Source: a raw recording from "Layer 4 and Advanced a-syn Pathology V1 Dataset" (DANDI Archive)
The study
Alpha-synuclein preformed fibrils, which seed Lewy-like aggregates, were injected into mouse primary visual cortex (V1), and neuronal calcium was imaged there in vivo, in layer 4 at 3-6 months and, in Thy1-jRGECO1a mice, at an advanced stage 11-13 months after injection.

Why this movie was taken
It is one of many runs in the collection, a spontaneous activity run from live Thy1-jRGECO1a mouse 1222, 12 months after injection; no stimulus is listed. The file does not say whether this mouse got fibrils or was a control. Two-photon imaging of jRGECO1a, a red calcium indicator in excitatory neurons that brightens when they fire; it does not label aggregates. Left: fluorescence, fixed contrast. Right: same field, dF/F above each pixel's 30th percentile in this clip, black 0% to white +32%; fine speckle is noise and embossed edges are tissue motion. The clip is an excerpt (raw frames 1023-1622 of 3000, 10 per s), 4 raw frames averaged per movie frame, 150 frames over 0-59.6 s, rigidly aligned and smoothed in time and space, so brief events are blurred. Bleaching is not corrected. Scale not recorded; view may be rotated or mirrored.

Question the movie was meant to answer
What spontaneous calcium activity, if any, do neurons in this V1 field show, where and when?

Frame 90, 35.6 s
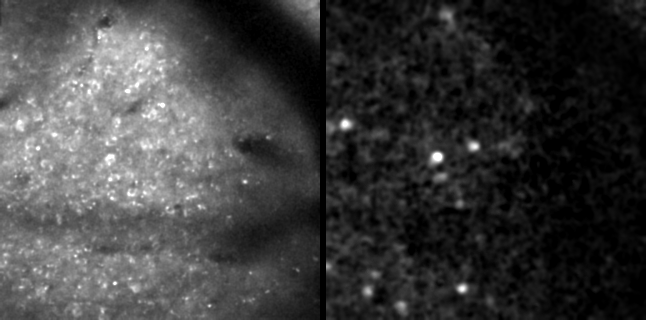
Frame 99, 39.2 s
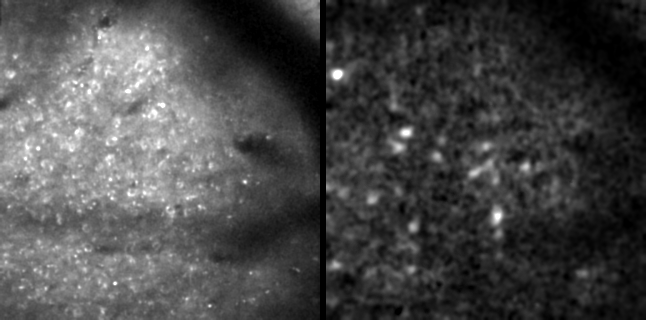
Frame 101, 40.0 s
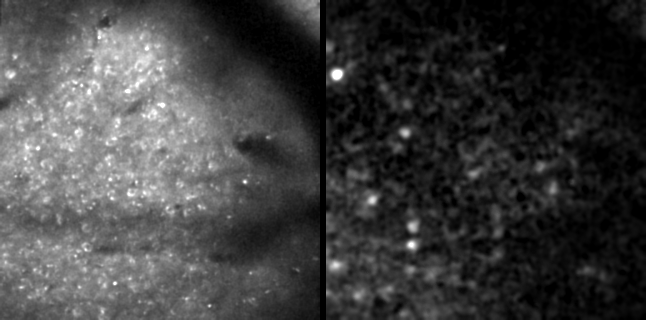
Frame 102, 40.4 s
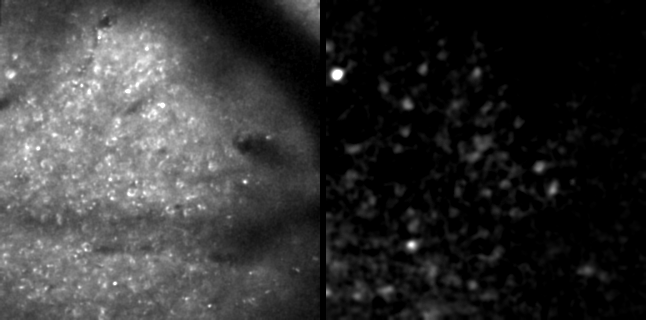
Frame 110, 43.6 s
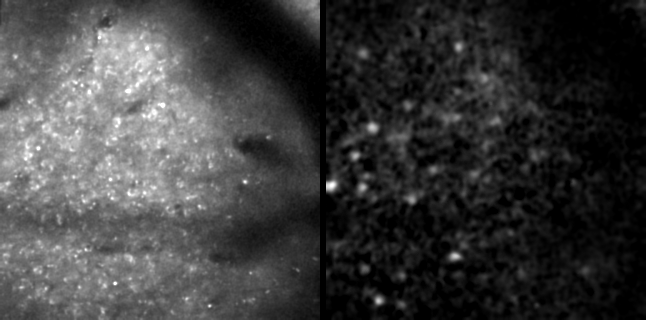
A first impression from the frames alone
One neuron holds a plateau of several seconds, then decays more slowly than the indicator should. Most somata are raised for about a second. This cell stays strong from 37.2 to 40.8 s while the diffuse signal rises and collapses around it, and its soma stands out in raw fluorescence. It is weak by 41.6 s and still faint at 42.4 s. The cited half-decay of 0.11-0.18 s makes simple indicator decay an unlikely cause of that tail. Tapering spikes, prolonged calcium entry, or slow buffering and extrusion in this cell are possible (inference). The cell is also raised in roughly ten other episodes, from 0 to 57 s, so it is an outlier in both rate and duration.

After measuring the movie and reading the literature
Busy neuron's long glow is two ordinary bursts
One unusually active neuron glowed for over four seconds, but the glow had two humps, shared in time with 4 of the 7 cells it usually fires alongside, and it faded within the range of other cells, so there is no good evidence of faulty calcium clearance.

Some decisive tests could not be run: the 10 Hz raw frames, spikes, behaviour and injection status are unavailable. One measurement runs partly against my reading: in 7 of 7 decays this cell is above the median of its peers at 1.2 s (percentiles 54-94), and in 6 of 7 at 1.6 s. It is mildly slow, but within the range of other cells.

The neuron is real and busy. It is above 15% dF/F for 32% of the minute, first of 84 active cells. By number of transients it is not extreme: 11 of 84 have more small peaks and 2 more large ones. Its 4.8 s run is rare but not unique; 2 of 84 cells here, and some in 5 of 5 other movies, last as long.

The 'plateau' is partly made by display. The dF/F panel clips at +32%. Underneath, the cell climbs to 57%, drops to 31% at 39.6 s, and climbs again to 57% at 40.4 s. The dip occurs when surrounding neuropil is brightest and survives without subtraction and in pixels that never saturate. Motion is at most 0.35 px.

The episode is shared by a small group. With the episode held out, 7 of 83 other active cells correlate above 0.5; 4 of those 7 then show the same two humps, against a time-shifted average of 0.28 and maximum of 3. Three partners do not, and only 6 of 83 cells overall do. That favours shared firing over a fault private to one neuron; what drives it is untested.

The decay after the plateau is ordinary: 64, 31 and 20% of peak in successive 0.4 s bins, percentiles 25, 41 and 54, with a later shoulder at 67-79. It is the lowest of the cell's seven decays at 1.2 s, and the 42.4 s signal is a re-rise. A model including the averaging fits with a 0.15 s half-decay plus weak residual drive; 0.6 s or longer leaves too much fluorescence, but 0.3 s is not excluded.

Averaging, smoothing and the 60 s excerpt could produce an apparently slow fall and hide short bursts within each hump. They do not produce the two humps. The excerpt also limits the peer comparison to 77 events.

The 0.11-0.18 s figure comes from stimulus-driven cells under anaesthesia (PMC6181368). Fibril-seeded cortex shows more activity and synchrony but unchanged kinetics (PMC8643497), and co-active groups are normal in mouse V1 (PMC8376248). No link to alpha-synuclein can be drawn, and nothing new remains beyond one example.

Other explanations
1. Display ceiling making it look flat: shown. Explains the flatness, not the 4-5 s episode. About 95% as contributor.

2. Averaging making decay look slow: 4-frame means plus 1-2-1 turn a 0.11-0.18 s half-decay after a long event into .80, .40, .1. Covers the first 0.8 s. Against: does not give the ~20% at 1.2-2.0 s.

3. Small slow clearance or buffering component in this cell: about 8%. For: 7 of 7 decays above the peer median at +1.2 s, 6 of 7 at +1.6 s. Against: all within peers (<=94th percentile), the plateau's decay is the lowest of the seven at +1.2 s, the 42.4 s signal re-rises, and a very active cell is expected to fire on after a burst.

4. Prolonged calcium entry or plateau potential: about 5%. Against: dip to 31% and matching humps in 4 of 7 partners. Within each hump only 10 Hz data can tell.

5. Edge motion or neuropil leak: about 1%. Shift <=0.35 px, uncorrelated; the soma dips when neuropil peaks.

6. Alpha-synuclein effect: not testable; injection unknown, aggregates unlabelled.

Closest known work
Nearest for the co-active group: PMC8376248 (passages opened), spontaneous co-active ensembles in layer 2/3 of mouse visual cortex, some cells correlated with locomotion. Same kind of event. Differs: GCaMP6, awake, no pathology, week-scale stability. Left as new: nothing beyond one more example.

PMC6181368 (passages opened): Thy1-jRGECO1a in V1, half-decay 110-180 ms by line (390 ms for AAV). Same indicator, promoter and area. Differs: anaesthetised, responsive cells after a visual stimulus. It matches the reader's 0.11-0.18 s.

PMC4846379 (passages opened): AAV jRGECO1a in V1, 390 ms; lysosomal puncta. Differs: viral expression, no pathology.

PMC8643497 (passages opened): striatal fibril seeding, somatosensory cortex, more spontaneous activity and synchrony, unaltered transient kinetics; cites earlier transgenic work with slower decay (not opened). Differs: area, seeding site, no single-cell plateau.

PMC11785254 (passages opened): cortical hyperexcitability after fibrils in rodents; no decay kinetics in the passages read.

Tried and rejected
Right-panel trace as a measure: clipped. Saturation as the cause of the dip or decay: up to 7 of 69 left-panel pixels in this event; never-saturated pixels give the same shape. Motion and neuropil as causes: rejected. Partners picked on the whole trace were circular, because the episode itself was included; replaced by the held-out test. Short-event peers only extended to all 77 peer events. Matching the soma in other mouse-1222 runs: different fields. Positive control: the detector found a >15% signal lasting 22 s at y99 x294 in rec_16238611, partly saturated and not pursued. Correction to my first draft: the longest runs in four opened movies are 6.4-8.4 s, not 5.2-8.4 s.

